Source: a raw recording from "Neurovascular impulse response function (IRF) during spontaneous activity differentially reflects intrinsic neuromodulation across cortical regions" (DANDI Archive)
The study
The authors image the dorsal cortex of awake, head-fixed mice with a wide-field microscope during spontaneous activity, to ask how neuronal activity, neuromodulator release and blood signals relate, and whether this depends on arousal and cortical region.

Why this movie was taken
It is one of many resting recordings, not chosen for its content; it may be uneventful. Male Thy1-jRGECO1a mouse, no stimulus. Mouse (Thy1_280) and green sensor (GRAB-NE) are inferred: the file says Thy1_293 with GRAB_ACh, but vessel patterns suggest swapped labels, so no behaviour traces are given. Four panels show the same field of one hemisphere (front up, midline at left; possibly rotated or mirrored). Left to right, brighter meaning more: neuronal calcium (-5.3 to +5.0% dF/F); probably norepinephrine (-5.4 to +2.4% dF/F); total hemoglobin change, i.e. blood volume (-3.0 to +3.8 uM); deoxyhemoglobin change (-2.9 to +3.0 uM). Processed change-from-baseline movies, lightly smoothed, two 10 Hz frames averaged, 0.2 s per frame, 0 to 37.4 s, excerpted from a longer run. Black is outside the brain mask. Single cells are not resolved; scale unrecorded; motion and bleaching not corrected by the movie's makers. Vessel outlines or dimming in panels 1-2 can be artefacts.

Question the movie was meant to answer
How do calcium, the neuromodulator signal and hemoglobin vary over time and across the cortex, and how are they related?

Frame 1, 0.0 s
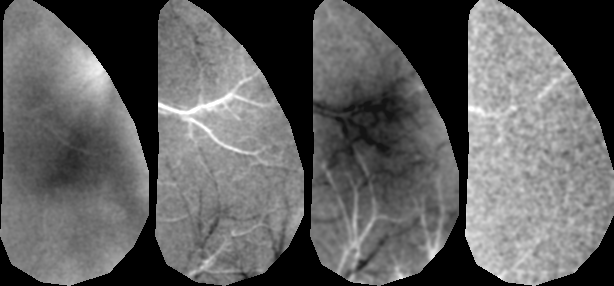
The dorsal cortex of one awake hemisphere is a sheet of excitatory neurons, which report calcium through jRGECO1a, fed by surface arteries and drained by veins. Noradrenergic axons from the locus coeruleus reach all of it, and the second signal probably tracks their norepinephrine release. In other studies, active neurons and their partners dilate arterioles within about a second, raising blood volume and usually washing out deoxyhemoglobin, whereas norepinephrine can contract arterial muscle and pericytes but can also raise flow [PMC12516802]. The recording asks how these processes relate when no stimulus drives them.

At this moment activity is regionally split: frontolateral neurons are well above baseline calcium, while central cortex, probably somatosensory, is below it. Blood volume is also low in central cortex, most strongly around a branching vessel from the midline, but that trough lies somewhat anterior to the calcium minimum, so the match is partial. Because blood lags neurons, it may reflect earlier activity. Posterior vessels hold more blood than baseline. Norepinephrine is fairly even across the tissue; its bright vessel tree is probably a residual blood or motion artefact, not release. Deoxyhemoglobin is already raised, by about 1 uM in frontal and medial tissue but hardly at all laterally, and by about 2 uM along the anterior branch and trunk of that same tree, which therefore is probably a vein. A single frame cannot establish coupling.

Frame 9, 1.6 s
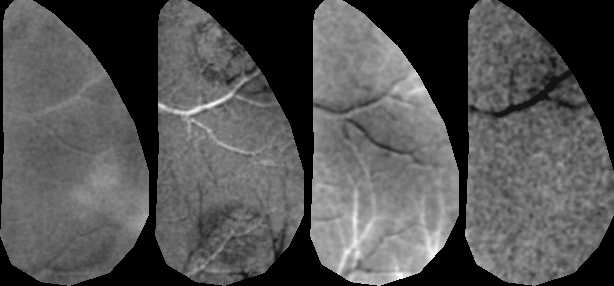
Blood is refilling the cortex while its oxygenation rises, the pattern expected of functional hyperemia. Neuronal activity reorganizes first: the frontolateral calcium peak has largely collapsed by 0.2 s, posterior neurons are relatively active at 0.6 s, and by 1.6 s only a weak central-lateral patch stands out. The central blood-volume trough shrinks gradually, then fills mainly after 0.8 s, leaving low signal confined to the vessel branches.

Deoxyhemoglobin stays level or slightly raised until about 1.0 s, then falls across the tissue by 1.4 s. In the branching vessel the drop begins laterally and reaches the midline end by 1.6 s, which supports a vein carrying fresher blood toward the midline sinus. Arteriole dilation is probably the driver, though one episode cannot rule out a brain-wide arousal effect.

The norepinephrine signal dims frontolaterally and then posteriorly, where calcium was high earlier. Because these patches have vessel-like texture, residual blood absorption is likelier than local loss of norepinephrine.

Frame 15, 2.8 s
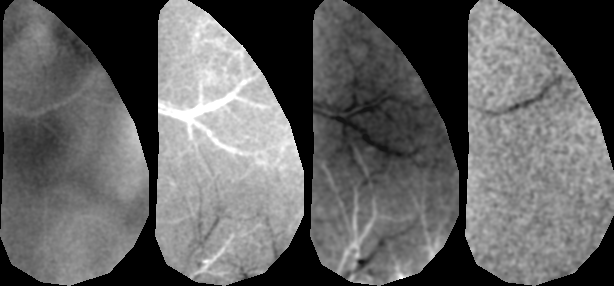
The hyperemic phase ends and reverses: blood leaves the cortex as deoxyhemoglobin recovers, consistent with arterioles narrowing and flow slowing. Blood volume falls gradually, then faster after 2.2 s, most strongly in anterior and central cortex, while posterior vessels stay filled. Deoxyhemoglobin rises across the tissue mainly after 2.4 s; the presumed vein's anterior branch stays low longest, as expected if it is still draining fresher blood. The more posterior branch loses blood volume while its deoxyhemoglobin rises by about 1 uM in step with the tissue around it, so it hardly stands out. It joins the same midline trunk and is probably a venous tributary draining tissue that is less washed out.

Neurons remain regionally independent. A central-lateral population strengthens by 2.0 s and activity shifts laterally; posterior neurons fall quiet at 2.0-2.2 s, then rebound by 2.6 s. The lateral activity has not yet raised local blood volume. The earlier frontolateral quieting could contribute to the anterior loss after a delay.

The norepinephrine signal rises as blood falls, especially anteriorly. Release could drive constriction, but the shared vessel pattern and absence of a clear lead leave residual hemoglobin absorption at least as likely.

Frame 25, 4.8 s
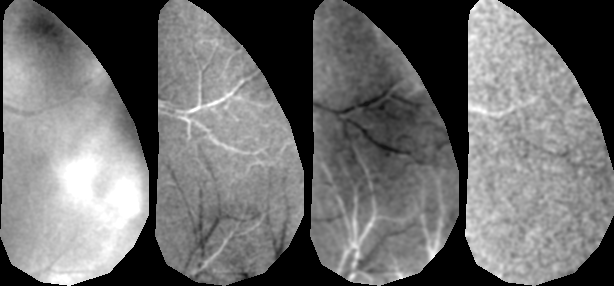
Neurons in posterolateral cortex ignite strongly after a lull, while the vessels only begin to recover from their blood-poor phase. A lateral calcium burst at 3.2 s is gone by 3.6 s; a larger one rises at 4.2 s, weakens at 4.4 s, gives way to a brief wide trough at 4.6 s, then returns as two intense foci at 4.8 s as calcium rises over much of the hemisphere, sparing the frontal pole. The foci may be connected sensory areas, perhaps engaged by self-generated movement, but no behaviour trace tests this.

Deoxyhemoglobin climbs by 3.4 s, consistent with slowed flow, then partly falls as blood refills anterior and lateral tissue after 4.0 s. That refilling precedes the strongest burst, so it could follow only earlier activity or an arousal change. The anterior branch clears laterally first again by 4.8 s, supporting midline drainage. The posterior branch also carries raised deoxyhemoglobin at 3.2-3.8 s and then clears from its lateral end, as a venous tributary should.

The norepinephrine signal falls despite the calcium surge; release may be waning, but returning blood could also dim it.

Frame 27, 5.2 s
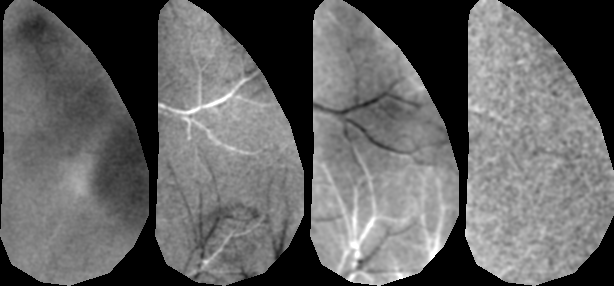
The posterolateral neurons fall silent almost as abruptly as they ignited, while blood keeps refilling the cortex. Calcium collapses in order: the far-lateral focus is already low at 5.0 s, the more medial focus persists until then with a weaker band reaching anterolaterally, and by 5.2 s only a remnant borders lateral cortex that is now below baseline. That drop in 0.4 s, despite jRGECO1a's decay time, suggests near-synchronous cessation of firing, perhaps a local down-state after the burst. The staggered endings suggest linked but separate populations.

Blood volume rises by about 1-2 uM in every region, slightly more posterolaterally, leaving the central vessel branches low. Filling this even probably reflects the 3.2-4.2 s bursts plus a shared, perhaps arousal-related, component rather than the latest peak. Deoxyhemoglobin falls modestly, and the presumed vein's high signal retreats to its midline end, again favouring drainage of fresher blood.

The norepinephrine signal changes by less than 0.5%, no more than its frame-to-frame flicker, so neither a release event nor an absorption step can be read from these two frames.

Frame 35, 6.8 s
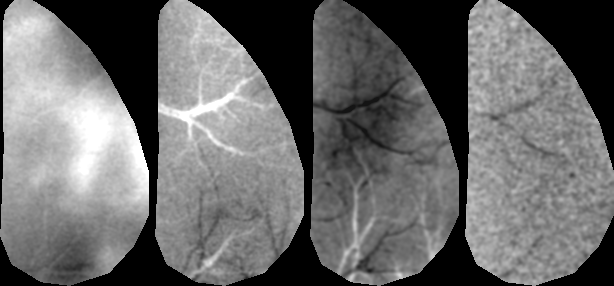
Blood crests and then leaves the cortex just as neurons move from scattered bursts to a near-hemispheric surge. A frontolateral focus flares at 5.4 s and is gone by 5.8 s; calcium recovers laterally by 6.2 s, then bursts at the lateral edge at 6.4-6.6 s, by the end of which central-medial neurons are quiet. By 6.8 s most of the hemisphere is active, sparing posterior cortex. Such recruitment suggests shared drive, perhaps arousal or movement.

Blood volume stays high until about 6.2 s, then falls, most deeply in central cortex. The loss precedes the surge, so it more plausibly follows the lull around 5.2-5.8 s. Deoxyhemoglobin falls to about 5.8 s, then recovers. The anterior branch clears laterally at 5.4 s, then to the midline; the posterior branch clears too by 5.6 s, as expected of a tributary of the same trunk.

The norepinephrine signal dips, then brightens unevenly as blood leaves, so release remains unproven.

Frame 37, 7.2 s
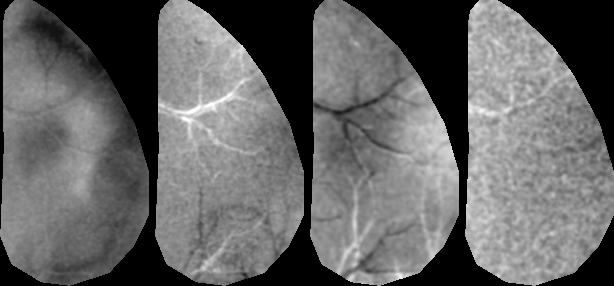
The hemispheric surge collapses within 0.2 s, and blood now enters the lateral cortex where neurons had just fired. By 7.0 s calcium persists mainly in an oblique central-lateral band, which fades further by 7.2 s; frontolateral neurons drop far below baseline and lateral ones also quiet. This repeats the earlier burst-then-silence sequence, suggesting brief shared drive followed by reduced firing.

Blood volume rises most clearly in lateral tissue, by about 2 uM by 7.2 s, while the central vein and nearby medial tissue stay low. Deoxyhemoglobin splits the same way: it rises in frontal and medial cortex but falls slightly in the far-lateral tissue that is filling. That local pairing of more blood with less deoxyhemoglobin is what hyperemia evoked by the 6.4-6.8 s lateral activity predicts, though it is only the onset and arousal could contribute.

The vein's trunk and anterior branch switch from low to high deoxyhemoglobin, perhaps carrying blood from the preceding low-flow phase. The switch shows no clear lateral-to-midline sequence, so motion may contribute.

The norepinephrine signal dims laterally where blood arrives, again favouring residual hemoglobin absorption over a change in release.

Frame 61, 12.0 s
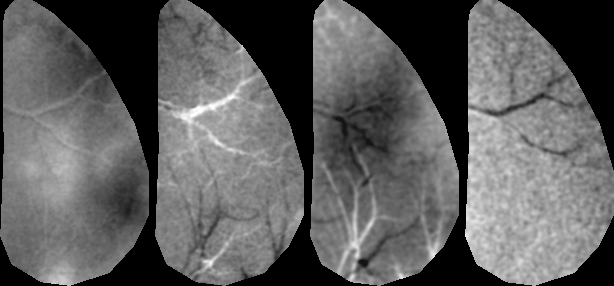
Blood supply and neuronal activity now change region by region, and several vascular changes trail calcium changes by about a second. A hemisphere-wide silence, deepest frontally, follows the surge at 7.4-7.6 s. Even so, the lateral hyperemia expected from the 6.4-6.8 s bursts peaks at 7.4 s, clears deoxyhemoglobin there, and fades only after about 9.2 s. By 10.0-10.6 s blood volume is low across most of the cortex and deoxyhemoglobin is raised, consistent with slowed flow.

Frontal and far-lateral neurons burst together at 9.8, 10.6 and 11.2 s, with quieter gaps, beside an oblique quiet band. Frontal tissue then gains almost 3 uM of blood between 10.0 and 11.2 s and loses deoxyhemoglobin, while central-medial cortex stays blood-poor: a local response, as functional hyperemia predicts. By 12.0 s the lateral burst has ended, leaving weaker central activity, while blood volume falls near the previously quiet band, perhaps a delayed response to it.

At 11.2 s the vein is clear laterally but not at its midline end; by 12.0 s the fresher blood has moved toward the midline, again supporting midline drainage.

The norepinephrine signal brightens at the blood trough, then dims frontally along filling vessels, as hemoglobin absorption predicts; no release event stands out.

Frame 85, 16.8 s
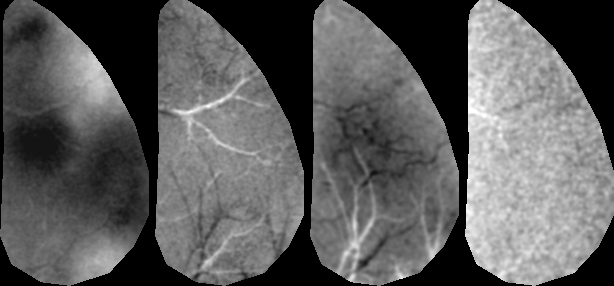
The cortex fills after a strong activation of its medial half, then goes through a second, more frontal cycle of firing and filling. At 12.2 s posterior and medial neurons surge together, and by 12.4 s the peak has moved to central cortex, sparing the frontal pole and the lateral edge. Blood volume then climbs everywhere and crests at 13.0 s, highest in posterior and posteromedial tissue, with low deoxyhemoglobin: functional hyperemia about 0.6-0.8 s after the surge. Central neurons fall quiet at 13.6 s as blood is already leaving, and deoxyhemoglobin recovers by 14.4 s.

A wide burst follows at 14.2 s, and frontal and far-lateral neurons fire together at 15.2 s, perhaps as linked motor and sensory areas. Frontolateral tissue fills by 15.4-15.6 s and its deoxyhemoglobin falls furthest, outlasting the filling. By 16.8 s frontolateral and posterior neurons are active around a sharply bounded silent central-medial population; central blood is low and deoxyhemoglobin rebounds.

The vein's anterior branch and trunk, deoxygenated at 14.4 s, clear laterally by 15.2 s and at the midline by 16.0 s, again supporting midline drainage.

The norepinephrine signal dims most around the 13.0 s blood peak, as absorption predicts, then recovers; release remains unresolved.

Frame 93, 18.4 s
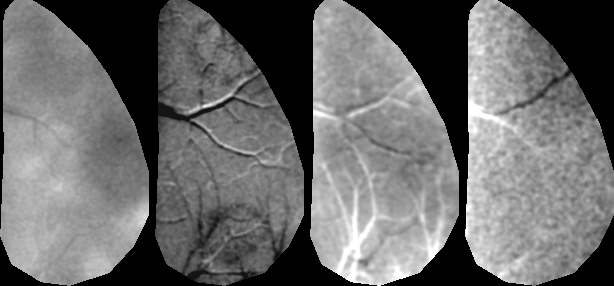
Cortical neurons pass through a deep, spreading silence and then recover together, perhaps as the mouse moves or becomes aroused. Frontal and lateral calcium both collapse by 17.0 s, and by 17.4 s the quiet zones have joined across central cortex, leaving posterior neurons first to recover. Central-medial neurons return at 17.6-17.8 s and lateral ones last; by 18.4 s activity is nearly even, with a posterolateral focus. This suggests sequential down-states ended by shared drive.

Frontolateral blood rises and deoxyhemoglobin falls by 17.4 s, a plausible response to the firing there at 16.6-16.8 s. Posterior and medial cortex refill from about 18.0 s, some 0.4-0.6 s after their neurons reactivate, so renewed firing is the simpler cause, with arousal adding breadth.

The vein's anterior branch clears while its posterior branch and midline end turn deoxygenated, as if draining differently perfused territories. However, paired bright and dark vessel edges from 17.8 s, strongest at 18.4 s, indicate brain motion, which limits this reading and fits a body movement.

The norepinephrine signal first dims along filling frontolateral vessels, then broadly, again favouring hemoglobin absorption.

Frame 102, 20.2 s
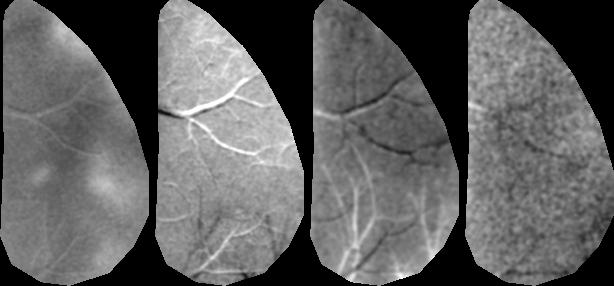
The cortex settles into a calmer pattern of activity during a hyperemic phase, then loses blood abruptly. Since the shared recovery, calcium has changed far less from moment to moment: the frame-to-frame swing is about 0.6%, against 1.4% during the bursting of the preceding seconds. Loss of the large burst-and-silence alternation right after brain motion is what a more aroused, desynchronized state would produce, though no behaviour trace confirms it. Deoxyhemoglobin falls from 18.8 s to a low at about 19.6-19.8 s with blood volume still high, so fresher blood is probably washing through. The vein's posterior branch has cleared by 19.0 s and its midline end last, again supporting midline drainage.

Blood volume then drops by about 1.2 uM in a single 0.2 s step at 19.8 s, almost equally everywhere. That is very fast and even for arterioles regaining tone, so movement, a pressure change or an optical effect may contribute; it stays low afterwards as deoxyhemoglobin rebounds.

Weak lateral foci at 19.2-19.6 s give way to a posterolateral focus by 20.0 s, joined by a smaller medial and a frontolateral one at 20.2 s, probably linked sensory and motor areas.

The norepinephrine signal jumps one frame after the blood step, so it follows rather than leads, favouring absorption over release-driven constriction.

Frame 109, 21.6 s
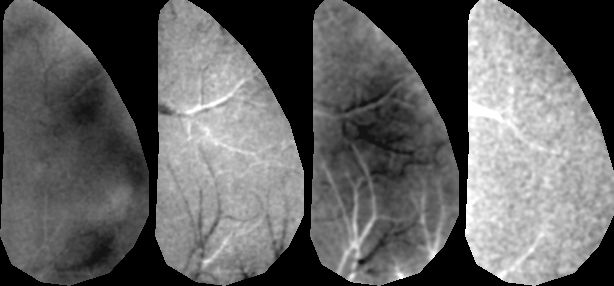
Oxygen supply to the cortex falls as central blood volume drops further and neurons quiet. Deoxyhemoglobin climbs almost everywhere between 20.2 and 21.6 s while blood leaves central tissue around the vein's posterior branch, consistent with narrowed arterioles and slower flow as tissue keeps extracting oxygen. That branch turns deoxygenated in its lateral segment by 20.8 s and to the junction by 21.2 s, supporting a venous tributary. The anterior branch then clears from its lateral end by 21.6 s, as frontolateral tissue regains some blood, plausibly a response to firing there at 20.2-20.8 s.

The posterolateral neurons largely quiet by 20.6 s, leaving a weak, fluctuating focus. Central-lateral and posterior populations are deeply silent by 21.4-21.6 s, and they sink there gradually over about a second rather than in one abrupt collapse. Posterior vessels fill, but the posterolateral burst evokes no clear local hyperemia, so coupling is not uniform.

The norepinephrine signal keeps mirroring blood region by region: it brightens by about 1% in central-medial cortex as that trough deepens and dims frontally as blood returns there. Absorption can therefore explain it, and no release event stands out.

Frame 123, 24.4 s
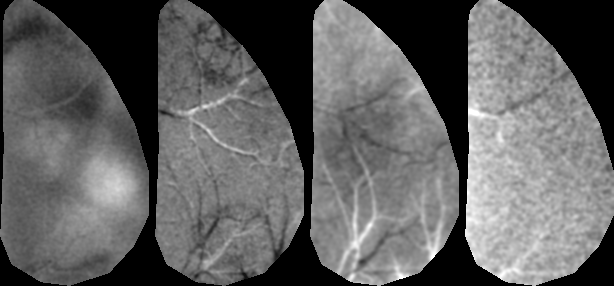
The cortex leaves its oxygen-poor phase as blood returns, following a chain of regional neuronal activations. Deoxyhemoglobin peaks at 22.0 s, the highest so far in central-medial tissue, after the long blood trough. Lateral neurons fire at 22.6-22.8 s, an oblique central-lateral population replaces them at 23.0 s, and by 23.4 s calcium is modestly raised across frontal and central cortex while posterolateral neurons go silent. A frontolateral focus at 24.0 s then gives way to a strong posterolateral one with a weaker medial partner. This resembles the 20.2 s pairing, supporting recurring recruitment of linked areas. The swings are growing again after the calm that began near 18 s.

Frontal blood rises from about 22.2 s, before the lateral firing; the central trough fills mainly after 23.4 s, as deoxyhemoglobin falls. The central refill trails the oblique activation by about a second, compatible with functional hyperemia, but its breadth also fits arousal. The latest burst is too recent to explain it.

The vein's anterior branch clears by 22.6 s and its posterior branch later from its lateral end, leaving the midline trunk deoxygenated, as expected for drainage.

The norepinephrine signal falls most frontally, along filling vessels, so absorption remains likelier than reduced release; paired vessel edges at 24.0 s also indicate motion.

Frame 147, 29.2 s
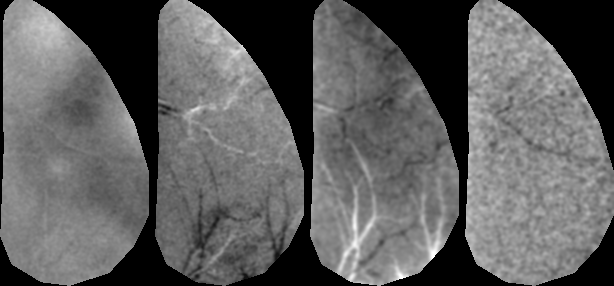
Two strong activations, first lateral then central, are followed by a lateral hyperemia, while a weaker lateral burst draws only a small one. The posterolateral focus grows at 24.6 s into the most intense lateral burst of the recording so far, and central neurons surge at 25.4 s while far-lateral ones go quiet. Lateral tissue fills by about 2.5 uM, peaking at 26.0 s, 1.4 s after the first burst, and both vein branches and then the trunk carry fresher blood.

Far-lateral and frontal neurons burst together at 26.8 s, more weakly. Most tissue is losing blood by then, but far-lateral blood rises about 0.5 uM by 27.6 s while central-medial cortex does not, so the response looks small rather than absent. A central surge at 28.0 s follows, leaving frontal and far-lateral neurons far below baseline by 28.4 s, perhaps in down-states. Medial and central blood then rises by about 1.5 uM to 29.0 s as deoxyhemoglobin, raised at 28.0-28.4 s, falls: a second delayed response in the region that fired. By 29.2 s calcium recovers frontally and frontolateral blood is low.

The norepinephrine signal dims at 26.0 s in the same lateral patch that fills and brightens frontolaterally at 29.2 s where blood is low, further favouring absorption over release.

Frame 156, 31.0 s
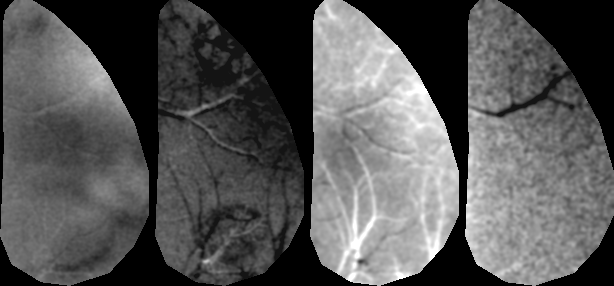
A strong functional hyperemia floods the cortex, most of all frontolaterally, after its neurons fire. The frontolateral burst starts at 29.4 s, peaks at 29.6 s while blood is still low, and collapses by 29.8 s, leaving a silent far-lateral population edged by an active band. Frontolateral firing returns at 30.0 s. At 30.2 s a surge recruits nearly the whole hemisphere, strongest in posterior and lateral cortex; it is weaker at 30.4 s, and by 31.0 s central neurons are quiet again.

Frontolateral blood begins rising around 30.0 s, then fills fine vessels and tissue to about 2.4 uM above baseline by 31.0 s, the fullest this cortex has been. The early, local start fits arteriole dilation after the 29.4-29.6 s burst, and the spread across the hemisphere is plausibly the delayed response to the 30.2 s surge, with arousal possibly adding to it. The vein's anterior branch first carries deoxygenated blood, reaching the midline by 29.8-30.0 s; fresher blood then follows the same route, nearly reaching the midline by 31.0 s. Frontal deoxyhemoglobin falls most, so that branch probably drains the hyperemic territory.

The norepinephrine signal plunges where blood rises, while the relatively blood-poor vein stays bright, strongly favouring hemoglobin absorption; release could still be falling underneath.

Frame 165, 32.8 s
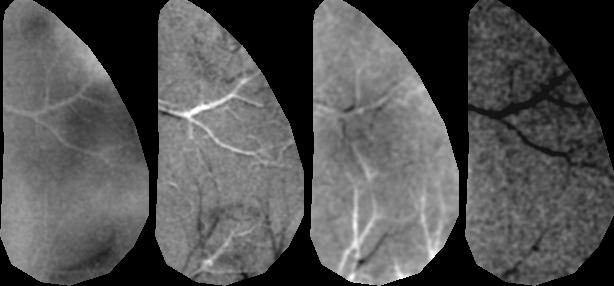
Fresher blood spreads through the cortex's veins after the hyperemia, while neurons pass from deep central silence into a medially focused surge. Far-lateral neurons fire at 31.2 s beside the silent center; by 31.6 s calcium is high across medial and posterior cortex, peaking in a small medial focus that lingers at 32.0 s. Activity then evens out, and by 32.8 s a central-lateral population is quiet again beside an active frontolateral edge.

Blood volume dips by 31.6 s, then rises by about 0.5 uM nearly everywhere at 32.0-32.2 s, including the medial and posterior tissue that had surged about half a second earlier, and falls broadly by 32.8 s. The rise is no larger there than laterally, so a response to the medial surge is likely but cannot be separated from a shared refill. Deoxyhemoglobin pauses around 31.8 s, then keeps falling to its lowest level by 32.8 s, as expected if washout outlasts filling. The posterior branch clears progressively, and a far-posterior vessel clears by 32.8 s, probably another vein.

The norepinephrine signal rises, dips and rises again opposite to blood volume, favouring absorption. The venous tree also brightens in the calcium signal as it clears, probably residual hemoglobin absorption rather than neuronal activity.

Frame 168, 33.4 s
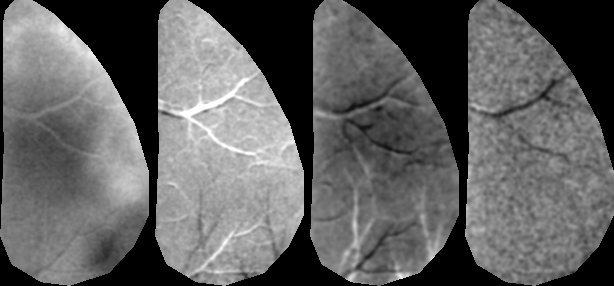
The cortex's hyperemia now ends abruptly: blood leaves, most deeply from central tissue, while deoxyhemoglobin rises almost everywhere, fastest at the end. This is consistent with flow slowing as neurons keep extracting oxygen, but most of the blood loss, about 0.9 uM, comes in one 0.2 s step at 33.2 s across the hemisphere, faster and more even than arteriole narrowing alone would suggest. The vein's posterior branch loses its fresher blood before the anterior one, suggesting the two drain differently perfused territories. The midline trunk then reverses early, perhaps fed by that posterior tributary, although paired vessel edges indicate brain motion and limit both the venous and the volume reading.

Neurons reorganize faster than blood. A brief frontolateral focus at 33.0 s disappears by 33.2 s, while an oblique lateral population becomes active. By 33.4 s frontal and lateral neurons fire around a silent central-medial zone that has spread from the central-lateral one, with a posterolateral population also silent. Blood falls too soon to be a response to this latest pattern.

The norepinephrine signal jumps one frame after the blood step and across the whole hemisphere. It lasts only that frame at full height, so a delayed absorption step plus shared flicker explains it better than release.

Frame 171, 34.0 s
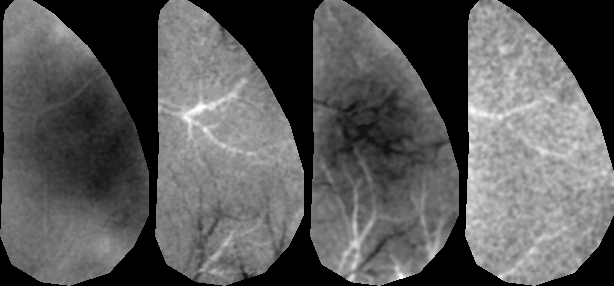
A wave of silence crosses the cortex from medial to lateral while oxygen supply falls. Central-medial neurons drop deepest at 33.6 s; by 33.8 s the trough has become a crescent farther laterally as its origin partly recovers, and a separate lateral population has gone quiet beyond a thin active band. The two zones merge by 34.0 s, with the deepest silence now in lateral cortex. Such an orderly advance within 0.4 s suggests a travelling down-state. A frontolateral focus flares at 33.8 s and fades.

Central blood volume is deepest at 33.6-33.8 s. At first the dark lines run along both venous branches with bright partner edges, which marks brain motion; a finer central network is still blood-poor at 34.0 s and could be constricted arterioles, but that identity is unproven. Posterior vessels stay filled. Deoxyhemoglobin climbs everywhere. In the anterior branch it recovers at the lateral end before the junction, as drainage predicts, while the trunk turns early in step with the posterior branch that feeds it; the far-posterior vessel follows, supporting its venous identity.

The norepinephrine signal settles by about 0.5% as frontal and posterior blood starts to return. That is within its flicker and in the direction absorption predicts, so no change in release can be claimed.

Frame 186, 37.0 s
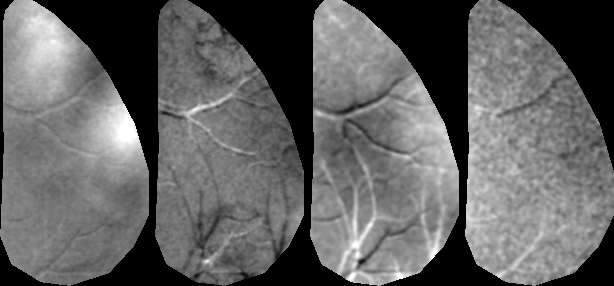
The cortex refills with blood in two steps, first frontally and then across lateral and central tissue just as frontal and far-lateral neurons ignite together. Frontal tissue gains about 2 uM by 34.4-34.6 s while central cortex stays blood-poor. That local filling comes about a second after frontal and frontolateral neurons fired at 33.4-33.8 s, as functional hyperemia predicts, and the vein's anterior branch carries fresher blood from its lateral end by 34.8 s while the midline trunk stays deoxygenated.

The travelling silence clears by 35.0 s, leaving patchy, weak activity. Posterolateral neurons quiet at 35.6-36.0 s, the lateral edge starts firing by 36.2 s, and a central-medial population falls quiet at 36.4 s. The strong paired burst at 37.0 s repeats those of 15.2 and 26.8 s, supporting linked motor and sensory areas.

Central blood stays low until about 36.0 s, begins filling at 36.2-36.4 s and rises sharply by 37.0 s, most laterally, while deoxyhemoglobin falls broadly. Lateral firing from 36.2 s could have driven the lateral part, but filling of recently silent central cortex favours added arousal or movement.

The norepinephrine signal dims frontally as frontal tissue fills, stays fairly high over the central trough, then drops as blood enters there, as absorption predicts; falling release cannot be excluded.

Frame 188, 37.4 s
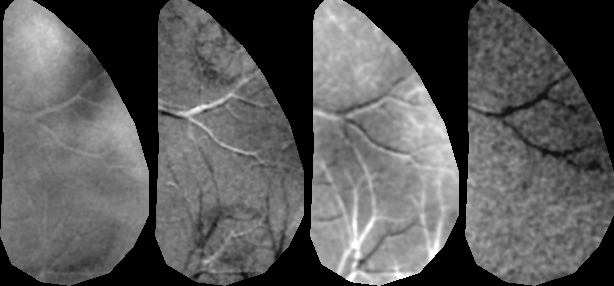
Fresher blood now sweeps through the cortex's veins as hyperemia builds and the paired neuronal burst breaks apart. Far-lateral calcium collapses by 37.2 s, while frontal neurons weaken but stay active to 37.4 s beside a quiet frontolateral strip. The two areas can thus ignite together yet stop separately, suggesting shared drive but local termination. Posterior neurons also dip at the end.

Blood volume keeps rising, most in lateral and frontal tissue, and deoxyhemoglobin falls broadly. The anterior venous branch deepens its earlier clearing; the posterior branch clears laterally at 37.2 s and to the junction by 37.4 s, with the midline trunk last. This again supports midline drainage, and the far-posterior vein loses its deoxygenated signal too. The lateral firing from 36.2 s could drive this washout, with arousal adding breadth; any delayed response to the 37.0 s peak lies beyond the movie.

The norepinephrine signal changes by 0.3% or less from 37.0 s to the end. That is below its frame-to-frame flicker, so two frames neither challenge the absorption reading nor reveal a release event.

